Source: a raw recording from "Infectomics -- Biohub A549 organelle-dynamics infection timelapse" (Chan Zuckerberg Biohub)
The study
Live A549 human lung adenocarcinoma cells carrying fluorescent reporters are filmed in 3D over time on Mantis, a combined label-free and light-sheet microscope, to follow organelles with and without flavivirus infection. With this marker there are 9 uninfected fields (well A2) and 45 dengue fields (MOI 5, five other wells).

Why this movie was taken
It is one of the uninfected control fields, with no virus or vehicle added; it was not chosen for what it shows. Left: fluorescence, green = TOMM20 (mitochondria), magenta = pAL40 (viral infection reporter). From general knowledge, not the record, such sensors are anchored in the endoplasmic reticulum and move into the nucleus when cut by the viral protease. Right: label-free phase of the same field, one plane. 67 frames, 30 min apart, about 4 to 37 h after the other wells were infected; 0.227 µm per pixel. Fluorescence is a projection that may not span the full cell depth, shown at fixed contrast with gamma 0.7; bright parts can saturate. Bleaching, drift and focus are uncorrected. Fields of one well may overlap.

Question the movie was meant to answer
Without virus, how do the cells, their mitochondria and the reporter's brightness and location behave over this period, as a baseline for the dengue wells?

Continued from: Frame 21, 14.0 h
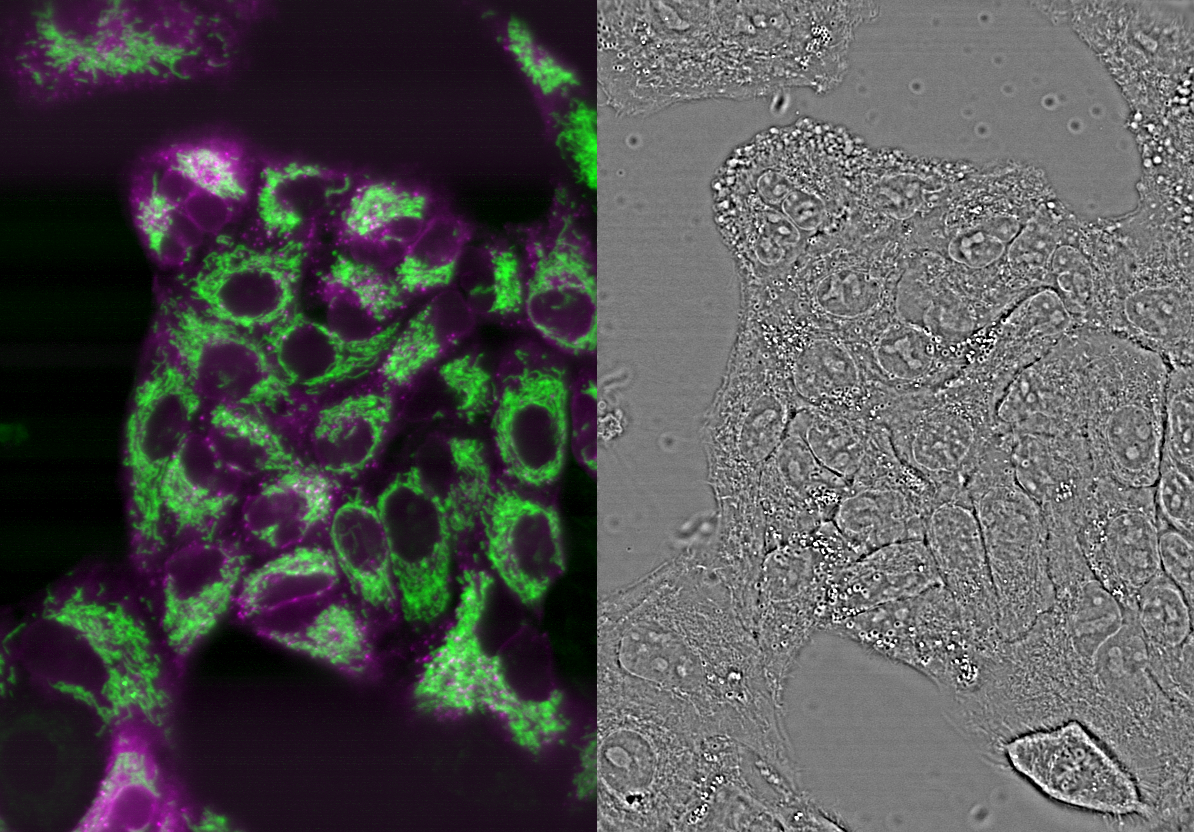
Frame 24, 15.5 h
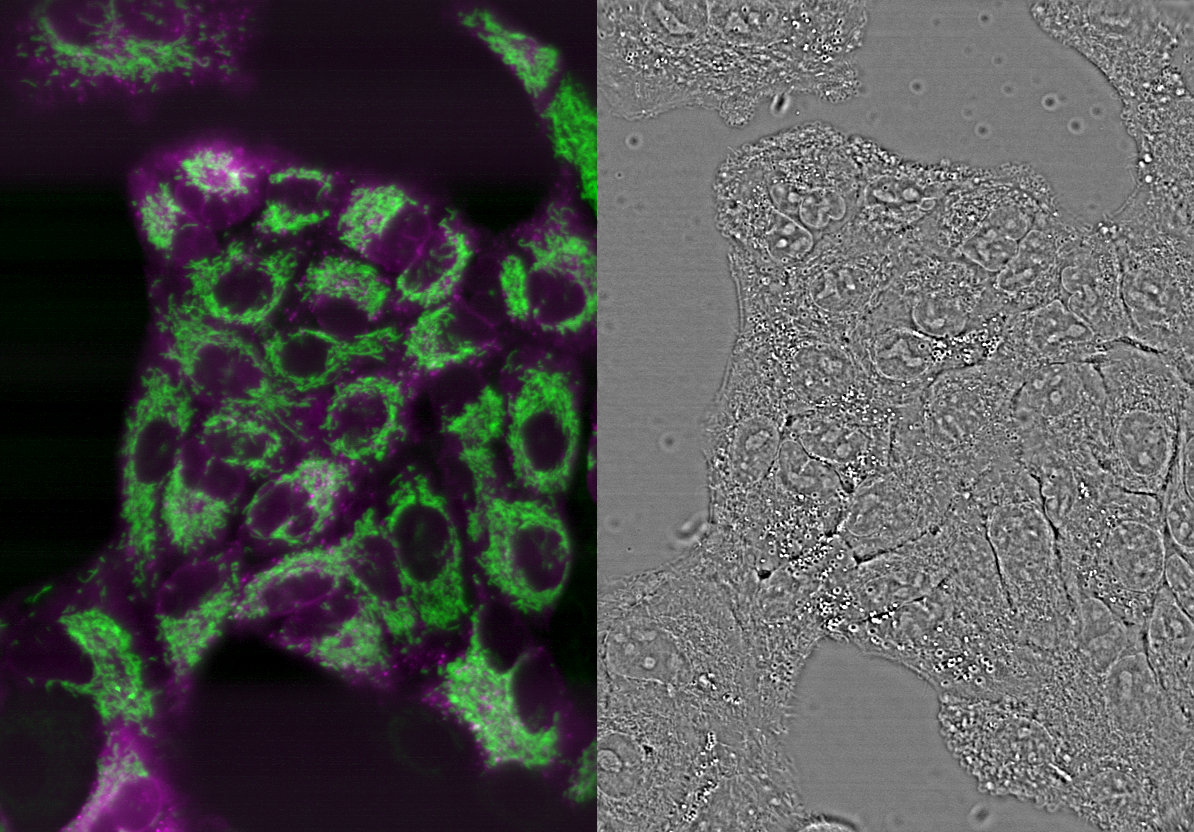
The large cell on the lower free edge has divided, confirming that its contraction was mitotic. By 14.5 h it was two bodies joined at a narrow neck, late in cytokinesis. By 15 h both were flattening, and by 15.5 h they have broad granular margins and visible nuclei, so contraction, cleavage and respreading took at most about 2 h. A very faint TOMM20 ring around one daughter's nuclear area suggests low marker expression rather than missing mitochondria, so this division is readable only in phase.

The corner daughters' margin is losing its coarse beading, as expected if the cortex settles and adhesions recover after mitosis.

Without rounding, other cells still rearrange their networks: mitochondria over a central nucleus become a ring around it, while a slender neighbour's ring opens and shifts toward one end, perhaps through microtubule transport or changes in nuclear position. Threads persist, and reporter haze and puncta show no clear, sustained nuclear gain.

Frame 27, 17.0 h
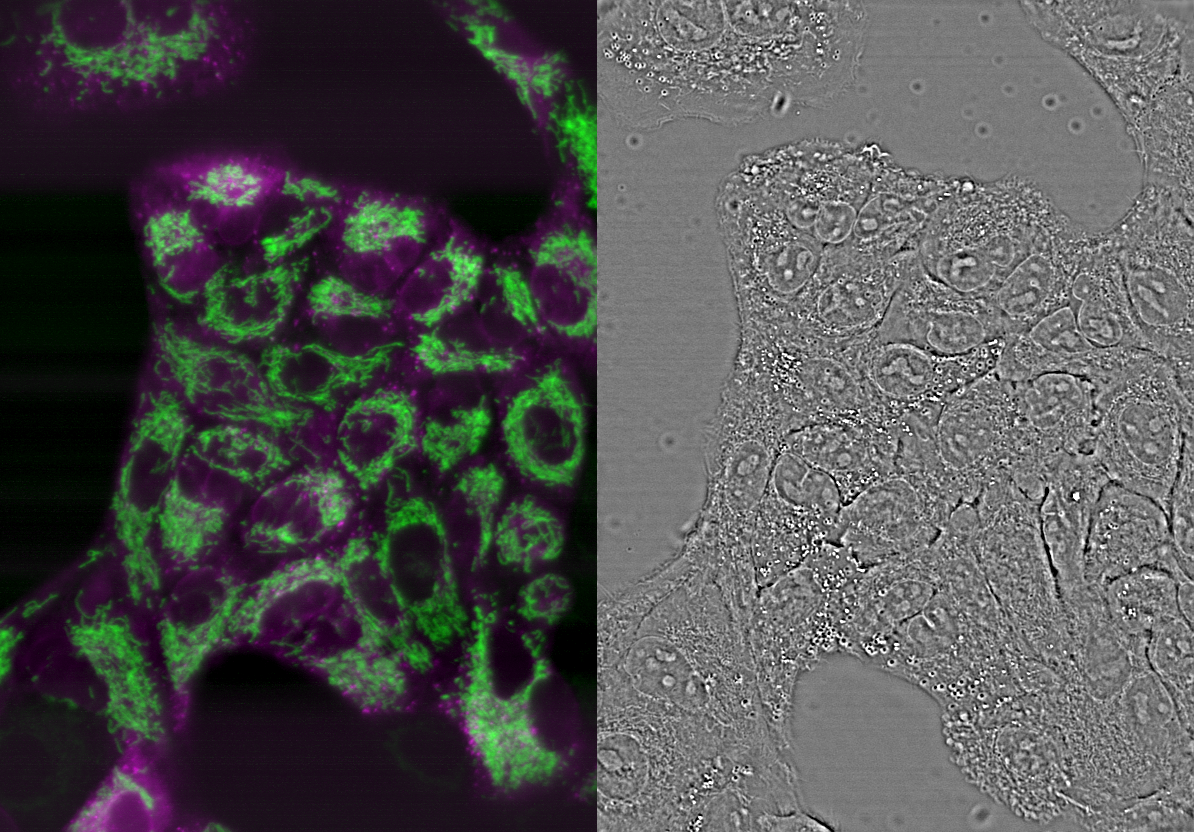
One more division passes inside the island. A cell near the narrow central cells, with mitochondria still ringing its nucleus at 16 h, is a tall, sharply bounded sphere at 16.5 h. By 17 h two lower bodies lie in its place, so rounding and cleavage took no more than about an hour. In the sphere TOMM20 threads surround a dark centre, probably condensed chromosomes excluding organelles. Each daughter now has its own curved set of threads, again without visible wholesale fragmentation. One daughter shows much less TOMM20, through unequal inheritance or its tilt and depth in the projection.

A partly visible cell across the upper gap smooths its ruffled margin into a thin lamella, probably as actin-driven spreading replaces local retraction. In a non-dividing cell near the island's outer edge, mitochondria extend into long, parallel threads, consistent with transport along aligned microtubules. Reporter puncta and nuclear haze persist without a clear, sustained nuclear gain.

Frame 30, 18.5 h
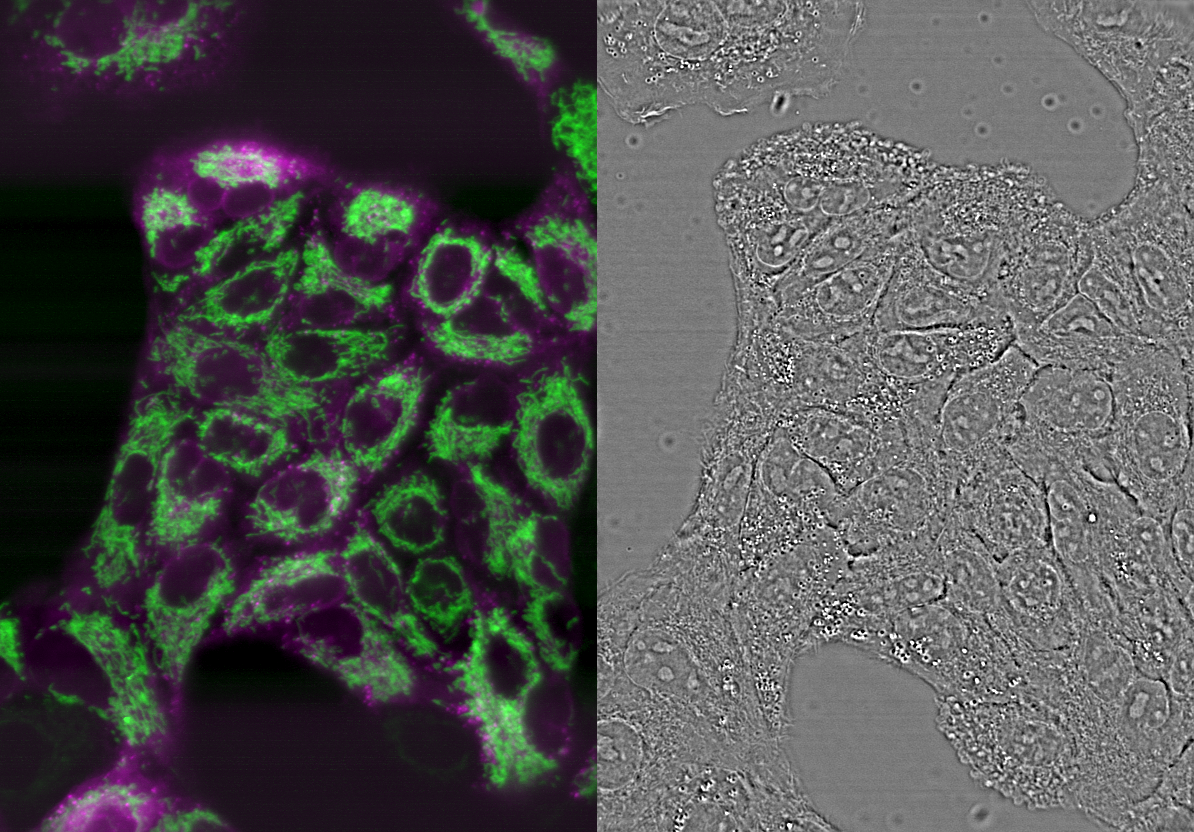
Another division passes, this time in a cell just inland of the lower free edge. At 17 h this cell was flat, with mitochondria around a large dark nucleus. By 17.5 h it was a bright-rimmed sphere, and by 18 h two daughters had separated. At 18.5 h each is flatter, with a TOMM20 ring around a nuclear area, so rounding and cleavage again took no more than about an hour. The sphere's TOMM20 looks dimmer but partly threadlike, probably because rounding carries some mitochondria out of the projected depth.

The better-labelled daughter of the 17 h division keeps its ball of threads until 17.5 h, then spreads them into an elongated network.

Without rounding, an upper cell closes its one-sided mitochondrial arc into a full ring. Its nucleus then stands out darker, but the nuclear reporter itself changes little (nucleus-to-surround ratio about 0.65 at 17 h, 0.55 at 18.5 h); the contrast comes largely from brighter surrounding cytoplasm, and nothing suggests cleavage. The reporter-rich corner daughter at the upper free edge spreads its overlapping reporter and mitochondrial signal above its two dark, reporter-rimmed nuclear compartments, fitting ER accumulation rather than nuclear release. A field-wide brightening between 17.5 and 18 h makes small intensity gains here unreliable.

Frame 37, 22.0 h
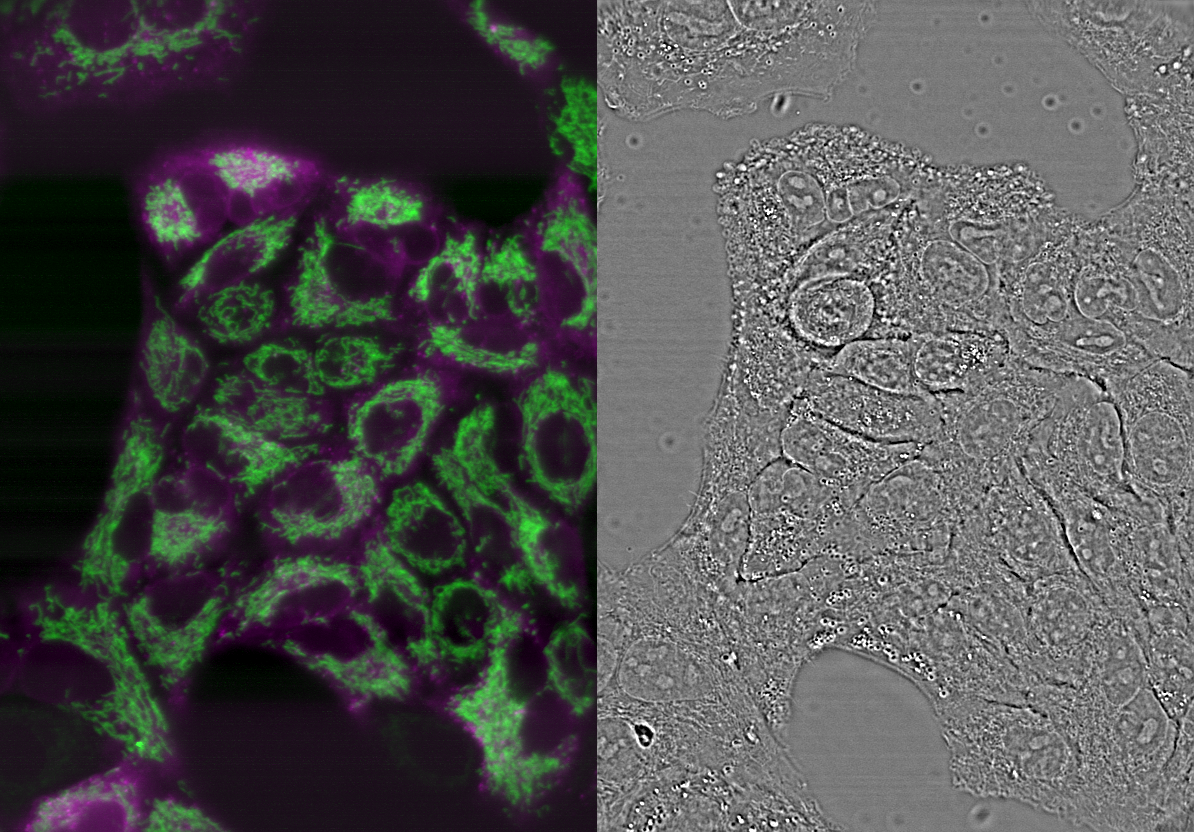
A cluster of neighbouring cells in the upper island is dividing in sequence. The first, still elongated with TOMM20 threads beside its nucleus at 20 h, is two compact daughters by 21 h, which remain sharply bounded at 22 h and so respread more slowly than earlier pairs. The neighbour with nuclear reporter haze is a sphere at 21.5 h, its dimmer threads parted by a dark band, probably aligned chromosomes; by 22 h two bodies have moved apart, one toward the free edge. The next cell, flat at 21.5 h, is now a sphere with threads around its centre, probably early mitosis. The clustering may reflect shared ancestry or chance.

The 18 h daughters keep TOMM20 rings for over 3 h as they enlarge, so a shift from ring to cap is not a fixed step after mitosis. Conversely, a non-dividing upper cell opens its closed ring into an arch, then irregular strands. The reporter shows no sustained nuclear gain.

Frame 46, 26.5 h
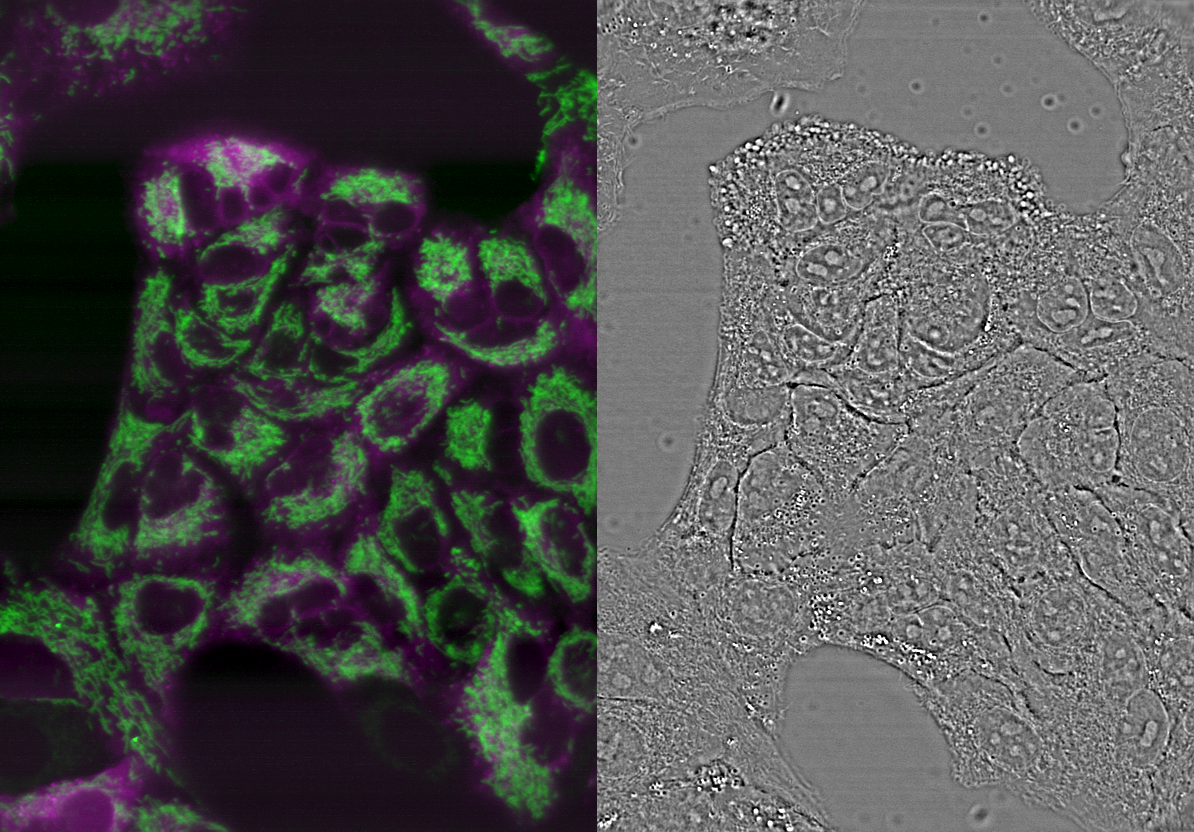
The upper-island mitotic cluster finishes and returns to interphase form. The cell that was a sphere at 22 h was indeed in mitosis: by 23 h it is two daughters with separate TOMM20 rings. Its large neighbour, flat at 22 h, is a sphere at 23 h. By 23.5 h it is a lower, blebbed body with two unequal TOMM20 clusters, probably finishing division, although phase does not cleanly separate sisters. Both clusters enlarge into loose threaded networks by 25 to 26 h, so organelle respreading here lasts well beyond cleavage.

As this cell broadens, an adjacent 21 h daughter holds its mitochondria in a crescent along the shared border, perhaps because crowding confines its cytoplasm. That pair has otherwise flattened, despite its slow start.

Reporter gathers within one of the new TOMM20 clusters at 23.5 to 24 h, then lies among the threads, fitting perinuclear ER or vesicles better than nuclear release. Several closely packed nuclei near the upper edge remain dark with reporter rims, supporting uncleaved sensor.

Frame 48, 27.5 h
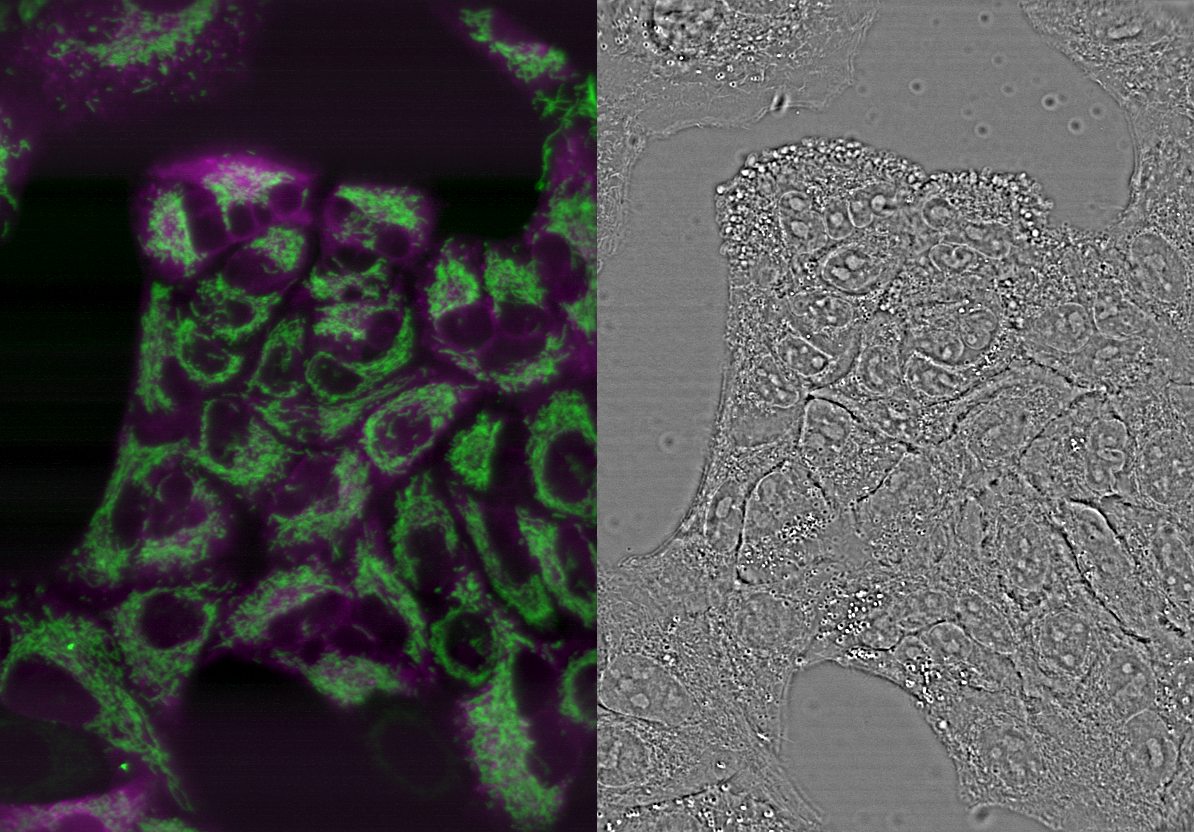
No cell rounds up at the sampled times, so the island is in interphase remodelling after its mitotic burst. Deep in the upper island, a cell with mitochondria gathered in loose strands at 26.5 h opens them into a thin, nearly closed ring around its nucleus by 27.5 h. Below and to its left, a neighbour extends its one-sided cap into an arc around a newly distinct dark nuclear area. Both shifts take about an hour without visible fragmentation, consistent with microtubule transport, though nuclear movement or tilt could contribute.

The granule-rich upper margin has drawn inward, and the nuclei just behind it shift the same way while the facing island's edge barely moves. This suggests local contraction or weaker adhesion rather than stage drift. Along this margin, threads push between two nuclei.

Reporter still outlines closely packed dark nuclear compartments there, some possibly lobes of one nucleus or a multinucleate cell, and shows no nuclear gain.

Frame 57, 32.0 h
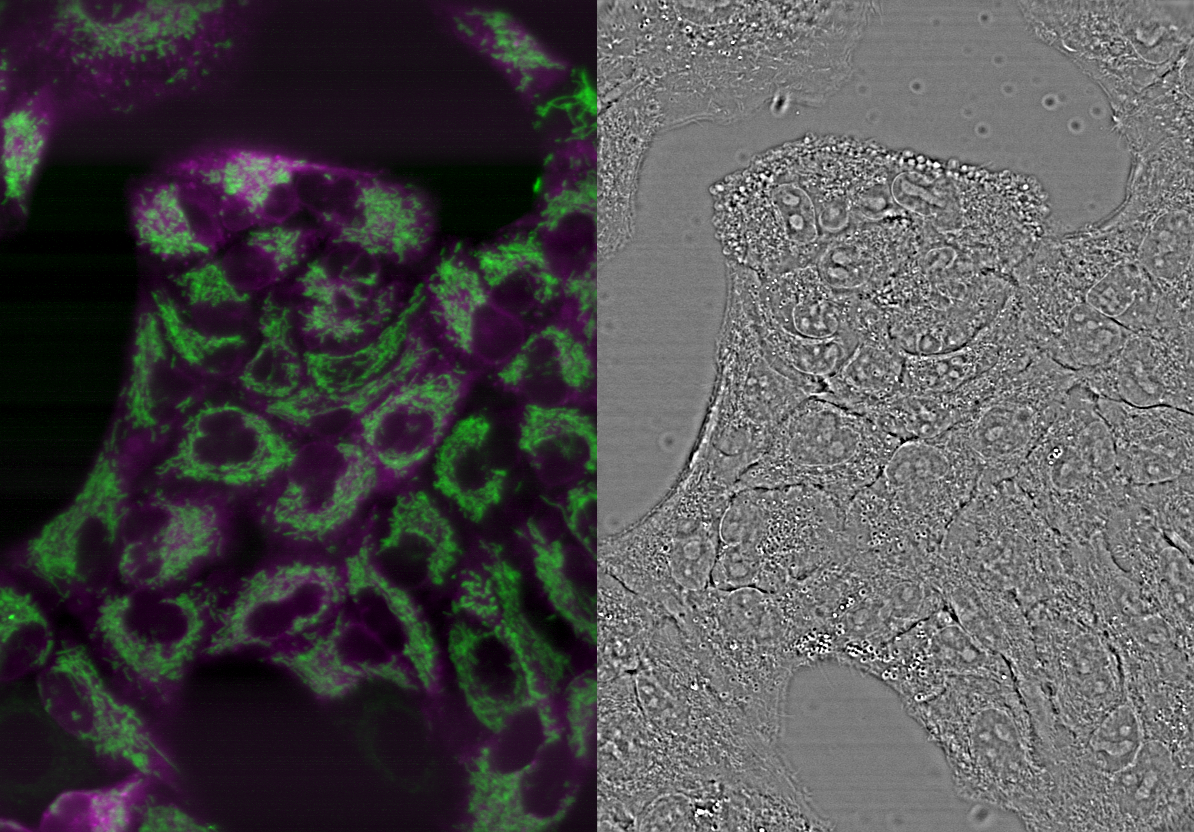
Proliferation continues while neighbouring interphase cells reshape. A flat cell with a large TOMM20 ring, near the island's outer side, is a bright-rimmed sphere full of threads at 29 h, with two dense bands in phase that are probably separating chromosomes. By 29.5 h two smaller TOMM20 rings lie in its place, and by 32 h both have loosened into arcs. The reporter-rich cell in the lower corner also rounds at 29 h, trailing fibres, loses its nuclear shadow at 29.5 h, then flattens with the shadow restored, so it probably divided at the field edge. Another cell, beside the lower free edge, contracts by 31 h, trailing retraction fibres; by 32 h two separate mitochondrial networks occupy the area.

One non-rounded cell near the lower right of the island holds short, bead-like mitochondria about 2 µm long at 29 h and still at 32 h, so interphase fragmentation can last hours without virus; local stress, fission or out-of-plane threads could explain it. Nearby, a cell unfolds a dense one-sided cap into a ring between 29 and 30 h, holds it for about an hour, then opens it to a C by 32 h.

The upper free edge fills its notch and smooths into a continuous arc by about 30 h, probably through spreading and actin tension. Reporter haze persists in a central nucleus, without clear nuclear gain.

